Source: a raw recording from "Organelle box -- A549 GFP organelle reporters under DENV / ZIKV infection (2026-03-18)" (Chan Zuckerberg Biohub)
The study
Live A549 human lung adenocarcinoma cells, each well carrying one GFP-tagged organelle marker, were imaged in 3D every 6 h on a spinning-disk confocal, uninfected (two wells) or infected with dengue or Zika virus. It is raw archive data, and the field was not chosen for what it shows.

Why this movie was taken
It is one of nine MAP4 fields from the dengue well, C1; the same marker was filmed in a Zika well (D1) and uninfected wells (A1, B1). Left panel: GFP-tagged MAP4, a microtubule marker, as a maximum projection that may not span the whole cell depth (gamma 0.7; the brightest parts can saturate). Right panel: label-free phase of the same field, one plane, reconstructed from brightfield. Scale 0.353 µm per pixel. Four frames, at 0, 6, 12 and 18 h after the first; filming began a few hours after virus was added, dose not given. No channel reports which cells are infected, or marks the nucleus. Cells can move, divide or detach unseen between frames. Bleaching, drift and focus are uncorrected, and fields of one well may overlap.

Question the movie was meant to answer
What, if anything, changes in the microtubule marker and in the cells' number, shape and arrangement over 18 h in a dengue-infected well, and does it differ from the uninfected wells?

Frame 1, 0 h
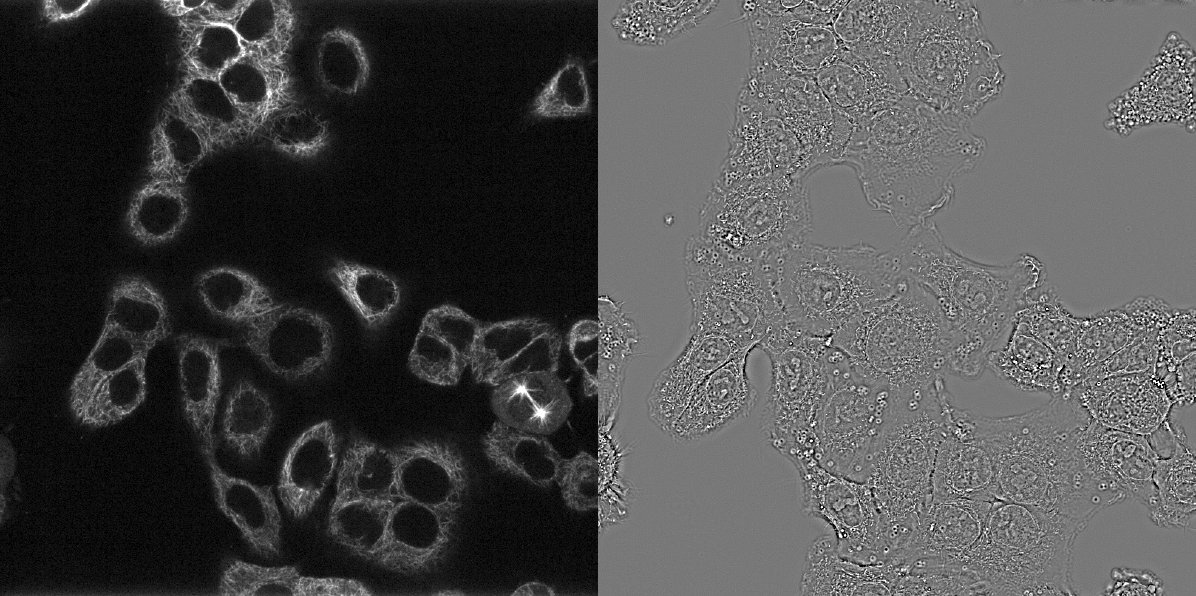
A549 cells are lung epithelial cells that grow in flat, contacting islands, and GFP-MAP4 binds along the sides of their microtubules. In interphase these tracks position the ER, Golgi and endosomes; at division they are rebuilt into a spindle. Dengue replicates on perinuclear ER membranes and, in other work, uses microtubule transport, so the experiment asks whether infection reshapes this network, or rounds, detaches or depletes cells, over 18 h.

At this early time the network looks intact. Most cells hold a dense filament mesh around a nucleus that excludes MAP4, and several polarise it, with thick bundles gathered on one side of the nucleus. The cells differ in brightness, probably through unequal expression or height. One rounded cell is in mitosis, its MAP4 concentrated in two asters at the spindle poles; a second, cut by the field's left edge, is rounded on retraction fibres with only a diffuse MAP4 haze, so it is probably dividing too. In phase, the islands have thin, spread margins reaching well beyond the filaments; the projection probably misses the basal layer, so dark gaps in MAP4 are not necessarily gaps between cells. A few peripheral cells are more compact and granular. Uninfected wells hold similar cells at this time, so this is probably normal variation. Nothing here identifies an infected cell, so this serves as the field's baseline, though not a virus-free one.

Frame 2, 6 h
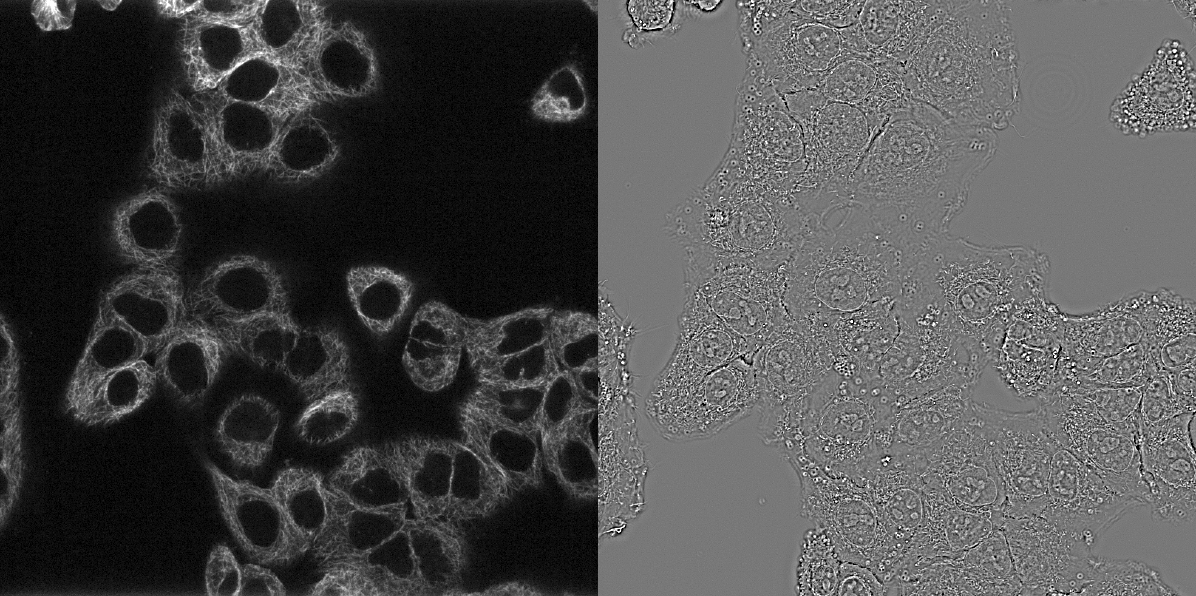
The cells are dividing, spreading and rearranging over this interval, with no sign of network collapse or cell loss. The spindle is gone, and the cluster around its site now holds only interphase meshes and more nuclei, so that mitosis probably finished and its daughters rebuilt their arrays. The rounded cell at the left edge has likewise been replaced by a flat, filament-rich margin. Near the centre, the dim-meshed cell that had the largest nucleus in view appears to have been replaced by two close-set nuclei in a sparse network, with a cell border between them in phase, probably sisters from an unseen division. Division is not over: at the upper edge a spread cell has given way to a compact body with a fan-shaped array and a second beside it, probably newly separated daughters.

Spreading continues too: in phase, a thin cell sheet has closed the bay between the upper and central groups, yet MAP4 stays dark there, supporting the earlier caution about such gaps. The neighbouring polarised cell has spread its one-sided bundles into a more even mesh, which fits microtubule turnover during a change of shape or direction.

The isolated granular cell stays compact, with a bright MAP4 cap now pressed into one side of its nucleus. Similar granular cells live in the uninfected wells, so the granularity itself is no sign of infection.

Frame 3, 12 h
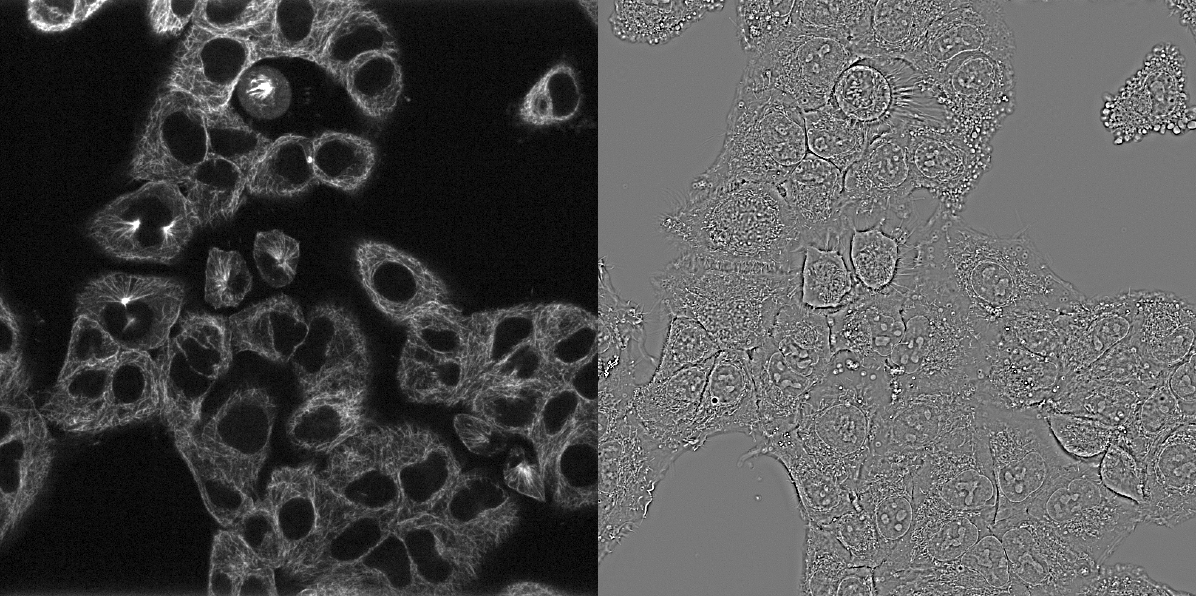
Many cells are now passing through division, caught at different stages. In two cells on the left, bright asters sit against a nucleus that still excludes MAP4, which fits prophase: centrosomes are nucleating more microtubules before the envelope breaks down. In the upper island, a rounded cell has lost its mesh and holds thick spindle bundles in a diffuse MAP4 haze, probably released as interphase microtubules disassembled; phase shows retraction fibres still tethering it.

Further on, two compact central cells with fan-shaped arrays are probably new daughters of the large cell seen there at 6 h. A similar pair lies at lower right, and another pair with rebuilt meshes is still joined by a bright midbody.

This cluster could reflect partial synchrony or chance, but shows no general mitotic block. Other networks remain intact, and the once-isolated triangular cell has elongated against its neighbours. The granular cell persists, and droplet-like granules now line the upper island's right edge, possibly stress or retraction, not proof of infection.

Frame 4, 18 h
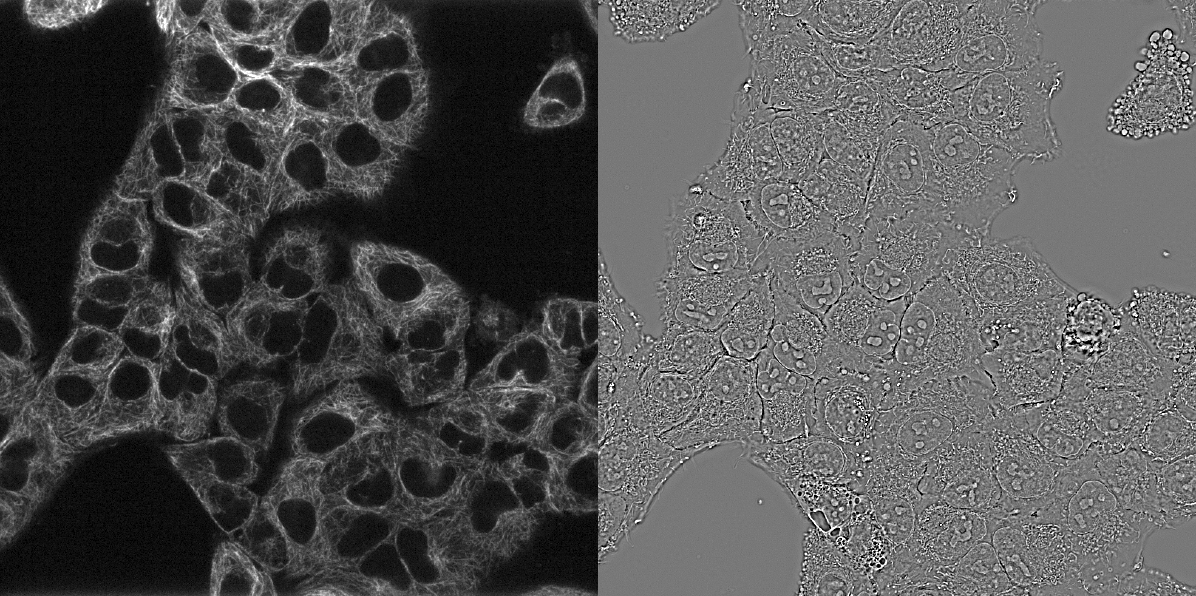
The dividing cells have returned to interphase and the islands have merged into a denser sheet, so division, with any immigration, still outpaces loss. No spindle or bright prophase aster remains; more nuclei and rebuilt meshes occupy those sites, and the two central daughters have probably flattened into the sheet. The upper island's right edge has lost its droplets and spread a thin margin, weakening the stress reading of those granules.

More suggestive, several cells now have kidney-shaped nuclei, indented by a rounded zone roughly 10 µm across, of finer, dimmer MAP4 rimmed by filaments and packed with fine granules in phase, so it is organelle-rich cytoplasm rather than a vacuole. Dengue can build such a compartment, with a bean-shaped nucleus beside it in the related Zika infection, but mature dengue ones appeared only at 48 h in astrocytoma cells [PMC8699624]. Indentation alone is not specific: about 58% of nuclei here have a clearly indented outline, against 17–41% in three uninfected fields and 22% in another dengue field at this time. Crowding, recent division, or a centrosome and Golgi could also produce it. The isolated granular cell argues against division as the only cause: it shows no division in the frames, yet a small MAP4-rimmed ring beside its nucleus at 12 h has become a zone about twice as wide.

Damage is local: the granular cell now carries large bleb-like spheres, which an uninfected granular cell also shows; a clumped, MAP4-poor body at the right, where an intact cell stood at 12 h, is probably a dying cell; and two adjacent lower cells have newly filled with vacuoles. None can be assigned to dengue here.

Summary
A549 cells keep a dense MAP4-decorated microtubule mesh around the nucleus, dismantle it to build a spindle, then rebuild it as daughters spread. At 0 h the islands were open and loosely joined, with intact meshes, some polarised to one side of the nucleus, one spindle, and a second rounded cell at the edge. By 6 h that spindle had gone, its cluster held more nuclei, a thin cell sheet had closed a bay, and probable new daughters lay at the upper edge. At 12 h mitotic figures were frequent: asters against two nuclei, a rounded cell with a spindle, compact pairs with fan-shaped arrays that are probably daughters, and a pair joined by a midbody. By 18 h all were in interphase again, and the islands had merged into a denser sheet. Nuclei wholly in view rose from about 29 to 48, partly through possible immigration, and cells covered about 77% of the field, up from 61%. Many nuclei were then kidney-shaped, several around a rounded, dim zone. Damage stayed local: a blebbing granular cell, a probable dying cell and two vacuolated neighbours.

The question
Cell number, packing and the area of MAP4 mesh all rise, with no wholesale microtubule loss, mitotic block or mass detachment. Three uninfected fields do the same: nuclei increase 1.6- to 1.9-fold and mesh area about doubles, so growth and spreading here look normal. The main candidate change is the indented nuclei with rounded, organelle-rich zones beside them. At 18 h about 58% of nuclei here are clearly indented, against 17–41% in the uninfected fields, but only 22% in a second, less crowded field of the same dengue well. The shape is therefore not specific to infection, and density may explain part of it. By contrast, the one Zika field examined shows large vacuoles, rounded zones caged by filaments and several clumped bodies at 18 h, so this marker can report strong damage. In other work dengue compartments matured at 48 h, against 24 h for Zika [PMC8699624], so a weak or absent dengue effect would be expected this early. No marker identifies infected cells, and intact networks may simply belong to uninfected or early-infected ones.

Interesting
1. Many indented nuclei at 18 h lie where probable daughters and prophase cells lay at 12 h, and two probable sister cells in an uninfected field also have divided, rimmed dark zones. Recent division could therefore shape them. Yet the isolated granular cell, with no division seen, went from a MAP4 cap at 6 h to a small ring at 12 h and a zone about twice as wide at 18 h. Confidence in the shape is high, in lineage moderate, in cause low. Image every 15 minutes with a nuclear marker, then stain for dsRNA and NS3, matching cell density across wells.

2. Mitotic figures cluster at 12 h, with probable daughters at 6 h and none evident at 18 h. A second dengue field also has most of its figures at 12 h and no clear one at 18 h, whereas the three uninfected fields show only scattered figures, some at 18 h. A medium change at infection might partly synchronise the cells, or this may be chance; fields of one well are not independent. Confidence is low. Count phospho-histone H3-positive cells across wells, including mock-treated ones.

3. The granular cell survives 18 h and blebs late while keeping filaments, but uninfected wells contain granular cells and a blebbing one, so this is probably not viral. The two cells that acquired vacuoles by 18 h have no equal in the uninfected fields viewed, while the Zika field has larger ones; Zika-induced vacuoles are described as a sign of paraptosis in neural progenitors [PMC9555206]. Confidence that the two look different is high, that dengue causes the vacuoles low. Combine viral antigen staining with annexin V, caspase and ER markers.

